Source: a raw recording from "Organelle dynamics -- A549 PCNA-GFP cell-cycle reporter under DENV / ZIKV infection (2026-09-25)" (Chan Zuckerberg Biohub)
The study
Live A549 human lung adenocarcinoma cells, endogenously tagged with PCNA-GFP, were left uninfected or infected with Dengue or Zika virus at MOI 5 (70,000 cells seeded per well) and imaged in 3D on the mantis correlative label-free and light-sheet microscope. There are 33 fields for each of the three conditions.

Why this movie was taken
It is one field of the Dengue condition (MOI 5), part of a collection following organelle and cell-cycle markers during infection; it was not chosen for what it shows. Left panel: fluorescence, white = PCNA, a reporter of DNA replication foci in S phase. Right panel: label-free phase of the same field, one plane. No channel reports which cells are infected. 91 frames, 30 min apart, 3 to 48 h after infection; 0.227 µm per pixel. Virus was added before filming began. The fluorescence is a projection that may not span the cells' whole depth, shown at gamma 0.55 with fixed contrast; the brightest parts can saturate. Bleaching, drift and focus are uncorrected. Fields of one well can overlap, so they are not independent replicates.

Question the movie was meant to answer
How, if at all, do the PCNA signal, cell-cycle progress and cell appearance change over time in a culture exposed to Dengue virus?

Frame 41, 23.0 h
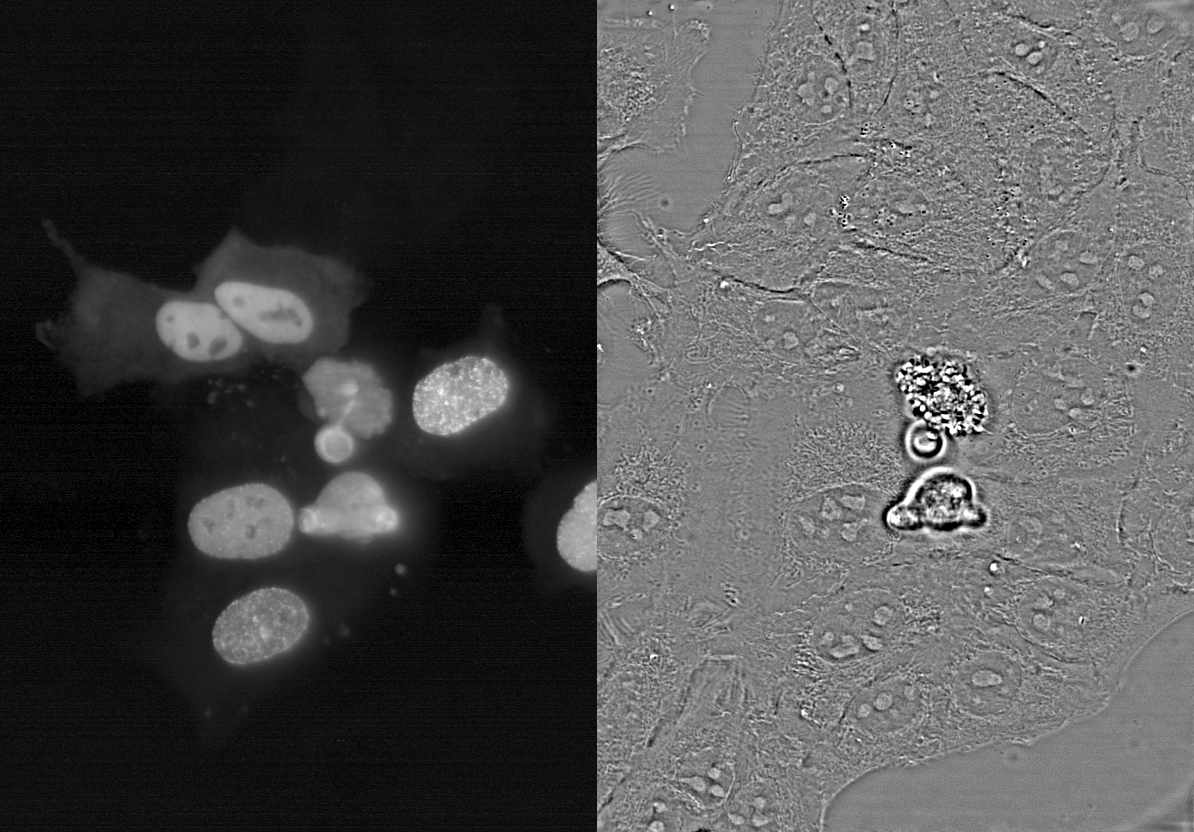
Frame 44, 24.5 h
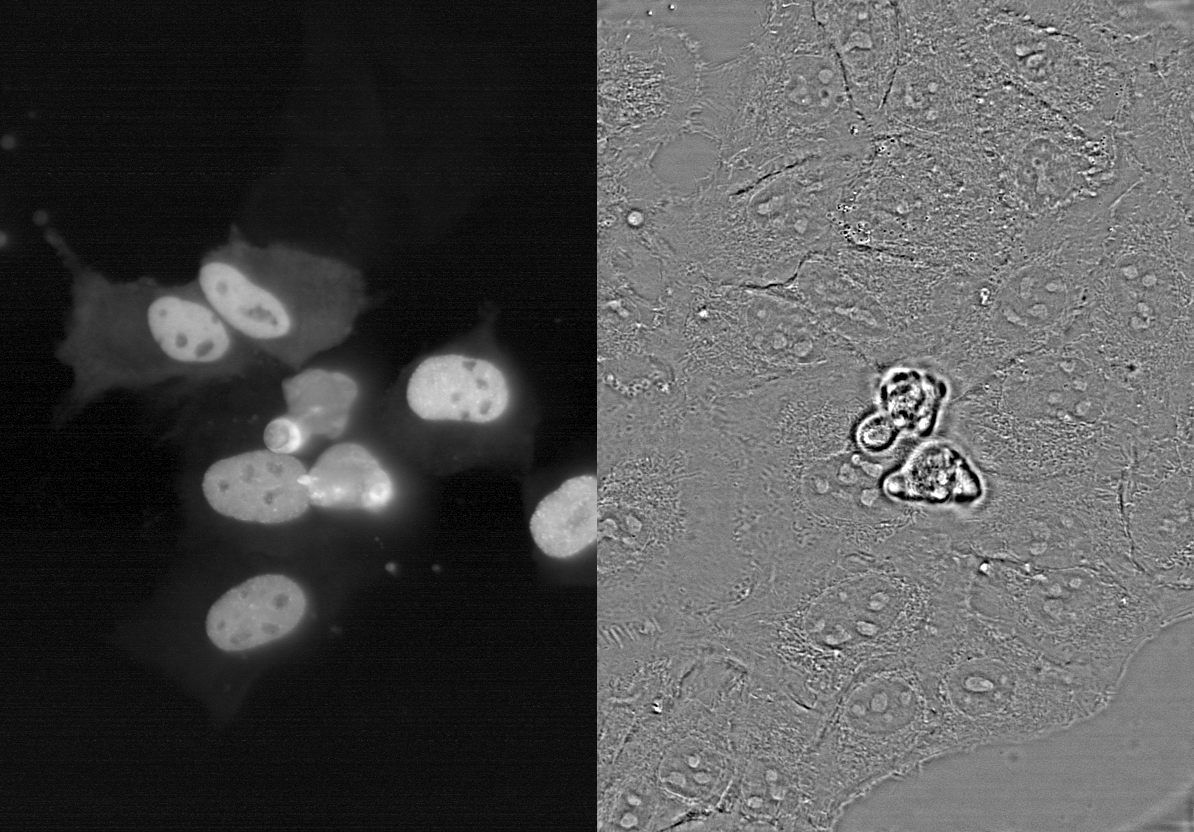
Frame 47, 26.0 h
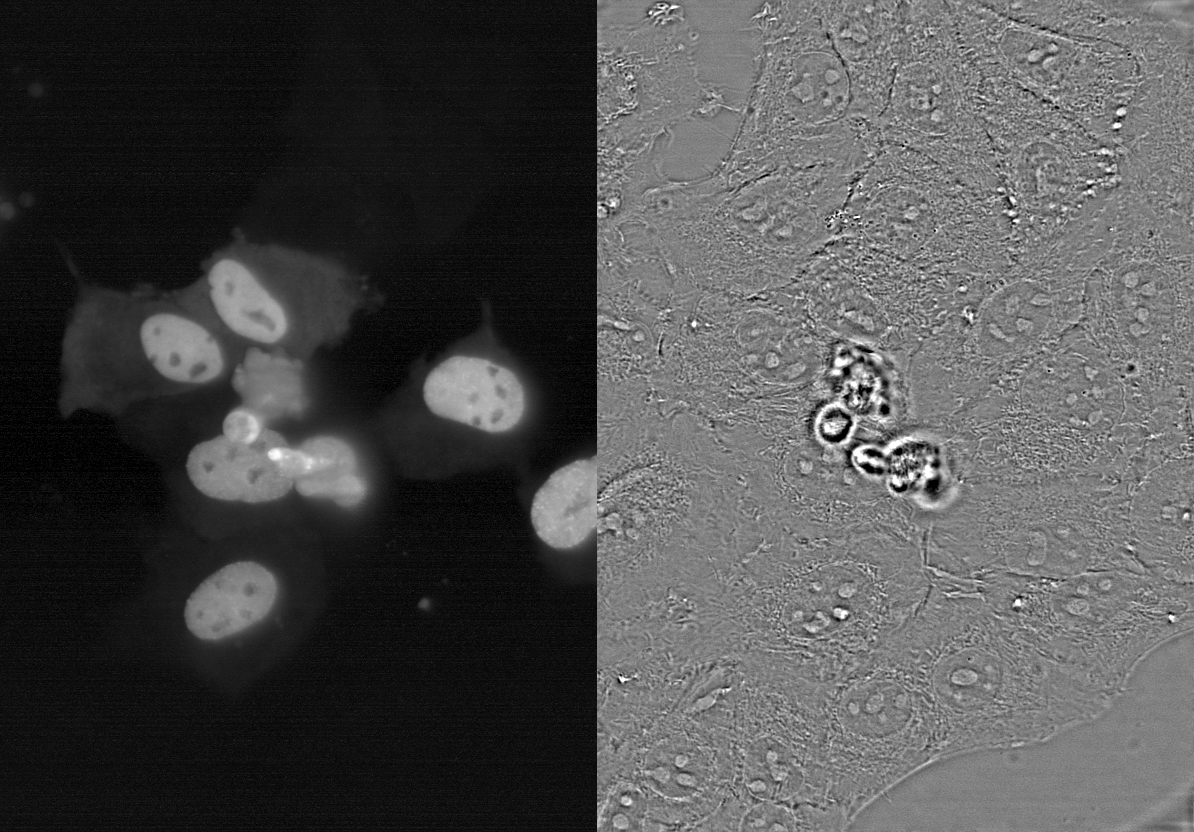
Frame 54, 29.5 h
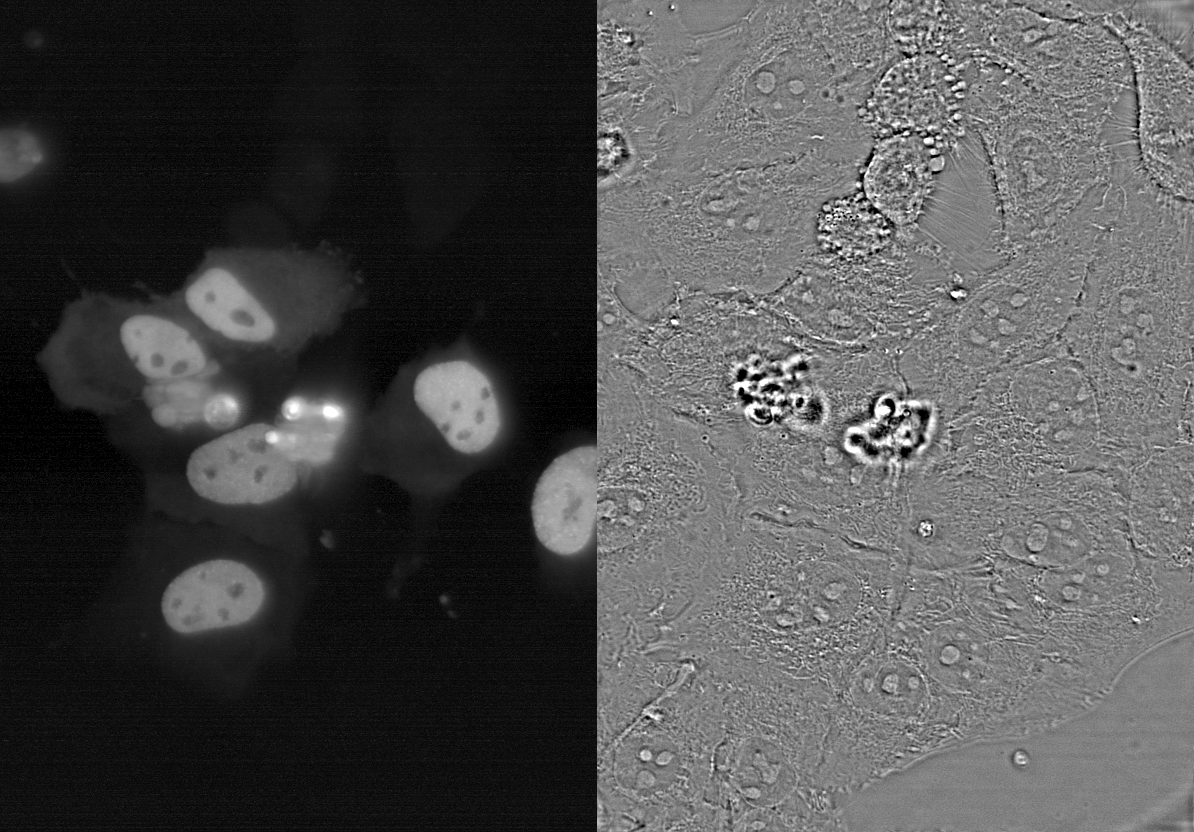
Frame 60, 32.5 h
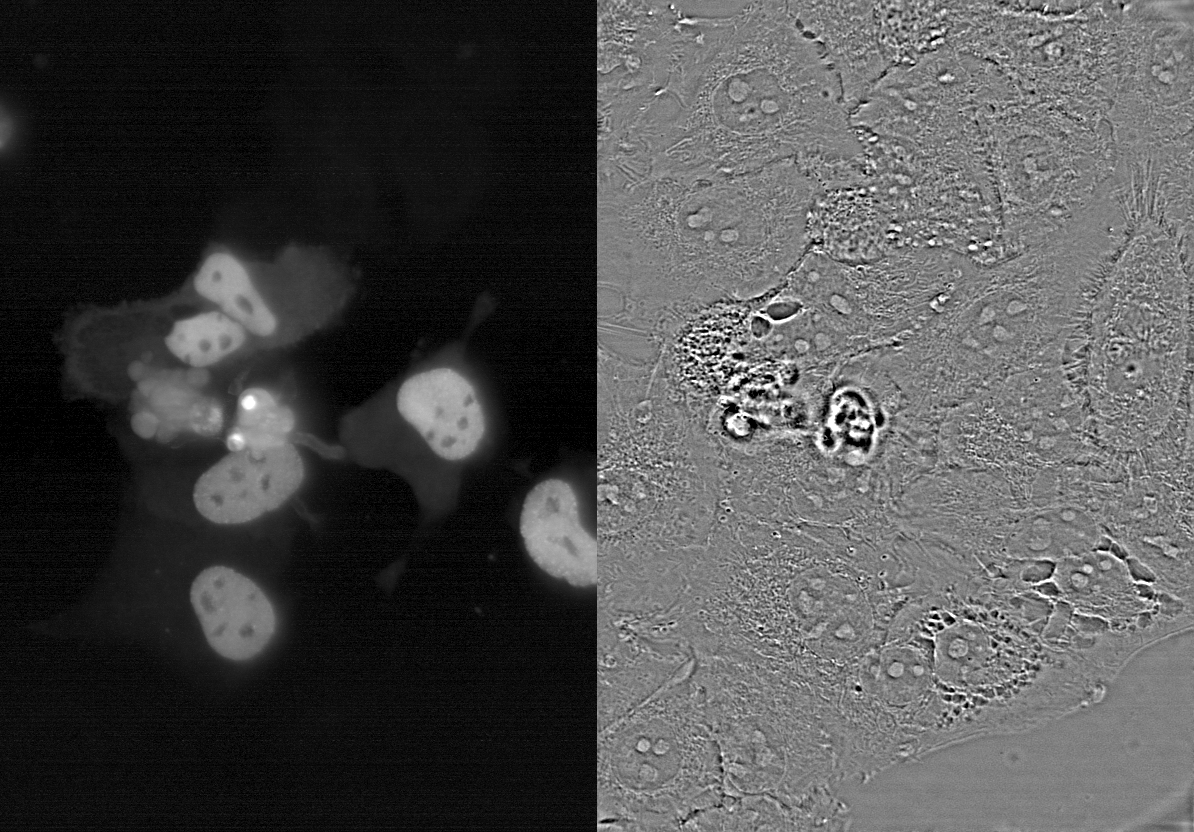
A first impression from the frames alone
All four post-S reporter cells fail to divide for up to 24 h while neighbours keep dividing. Seen: after losing foci, none of the four rounds up for mitosis; one dies at 45.5 h and three keep distinct nuclei at 48 h. Scarcely labelled cells divide at 28.5-29.5, 37-38, 41.5 and about 44.5 h. In three uninfected fields compared earlier, three reporter cells went from S phase to mitosis in about 4.5-6 h. Inference: a durable G2-like hold in a subset of cells, caused by infection, replication damage or an effect of the tag under stress. The cells form two related families, so they are not four independent cases.

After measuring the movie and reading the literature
Some dengue-exposed cells stop dividing after DNA copying
In two dengue-exposed fields, five of five cells that lost their DNA-copying spots around 22 to 24 hours and then survived at least 15 hours never divided, whereas about 13 unexposed cells divided within about 6 hours; whether the virus caused this was not tested.

What cannot be tested here comes first: no channel shows infection, DNA content or checkpoint state, and scoring was by eye, unblinded, in three Dengue, two uninfected and one Zika field.

The first reader saw four reporter cells finish S phase and fail to divide for a day. Three of four do. The two stacked cells and the upper-right cell lose their PCNA foci at 22.5-23.5 h. None enters mitosis: one dies at about 45.5 h, two are intact at 48 h. The fourth, at the field edge, does not divide either but keeps fine puncta, so it never clearly left S phase.

This is unusual for these cells. Their parents divided about 2 h after losing foci. In two uninfected fields about 13 cells divided 1.5-5.5 h after losing foci, including nine of nine that lost them after 20 h. A second Dengue field repeats the hold in a pair, one cell standing 25 h and one at least 15 h before death. So five of five late-loss cells that lived 15 h or more stayed undivided, from three families in two fields. Three other late-loss cells died within 4.5-7.5 h and say little. Against a complete block, two cells in a third Dengue field divided at about 24.5-25.5 h, though they had lost foci by 21 h. One Zika cell losing foci at about 17.5 h also failed to divide.

'G2-like' is uncertain. Foci normally coarsen late in S; 11 of 11 measured uninfected cells and both parents show it (coarse index 0.32-0.75). The three main cells do not (0.22-0.25), nor do two other Dengue cells, five of eight late losses in all. The other three coarsen normally, two of them then holding as in a true G2 arrest. The margin is narrow, and a projection missing part of the depth could hide late-S spots; it could not hide a division.

I favour, at about 55%, a late infection-associated failure to divide, with replication cut short in some cells. The cause is untested. In A549, Dengue-4 arrests translation, with eIF2alpha phosphorylation peaking at 24 h (PMC10653888), and that response slows replication forks elsewhere. The timing fits; possible delayed PCNA removal under histone shortage does not. Stress from neighbours dying just before is possible, and dividing unlabelled neighbours may be uninfected.

The record has no paper. S/G2 block is known for other viruses (abstracts). What remains new is live timing of focus loss and failed division under dengue exposure, in few cells.

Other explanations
1. Classical G2 hold after completed S (about 25%): the 0218 top pair coarsens normally, then holds; the three main cells lack that stage, but by a narrow, unblinded margin. DNA content not testable.
2. Bystander stress, phototoxicity or the tag without infection of these cells (about 12%): two neighbours die 1-2 h before focus loss. Against: uninfected bright cells under the same light and tag divide to about 46 h. Local signals are not excluded.
3. Chance, shared lineage or field choice (about 8%): few families, two fields, one well; 0269 cells still divide late.
4. Artefact. Projection, focus, bleaching and display cannot hide a mitosis: single nuclei are followed continuously and mitoses elsewhere are visible in several frames. They are unlikely to make foci vanish in 1-2 frames while nucleoli stay sharp. But a reduced projection that misses part of the depth could hide coarse late-S spots, so the 'skipped late S' claim is not safe from it, although parents and controls were imaged the same way.

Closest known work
Nearest opened: PMC10653888: same A549 cells, DENV4/ZIKV; eIF2alpha phosphorylation peaks at 24 h, translation arrest with DENV4. Same cells and timing; the passages read show no cell cycle or PCNA. Left as new: live single-cell timing of focus loss and failed division in a dengue-exposed culture.
PMC7366693 (opened): the stress response slows forks and DNA synthesis in U2OS; no dengue experiment in the passages read.
PMC9093132 (opened): ZIKV in neural progenitors causes unscheduled mitotic entry without checkpoint activation; opposite direction.
PMC5473577 (abstract opening only): rotavirus arrests cells in S/G2 with cyclin B1 loss; nearest in phenotype, another virus.
PMC5225315 (abstract opening only): DENV and ZIKV repress host translation.
PMC9937006 (abstract opening only): coronavirus S-phase arrest.
PMC3887112 (abstract opening only): parvovirus blocks mitotic entry.
PMC3899331 (abstract opening only): time-lapse of Vpr-induced G2 arrest and apoptosis.

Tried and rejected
Automatic tracking failed at times where dead cells overlap the upper cell and at the field edge (spikes), so fates were read by eye, unblinded. Nuclear area was too noisy as a DNA-content proxy. S-phase length was not used: about 11-12.5 h in main daughters, about 13-14.5 h in several controls, overlapping in other Dengue cells. Paired lobes in 0269 at f46 were checked as a failed case and are a real mitosis followed by death, which counts against a complete block. A last search on protein-synthesis inhibition and PCNA was refused, quota spent.

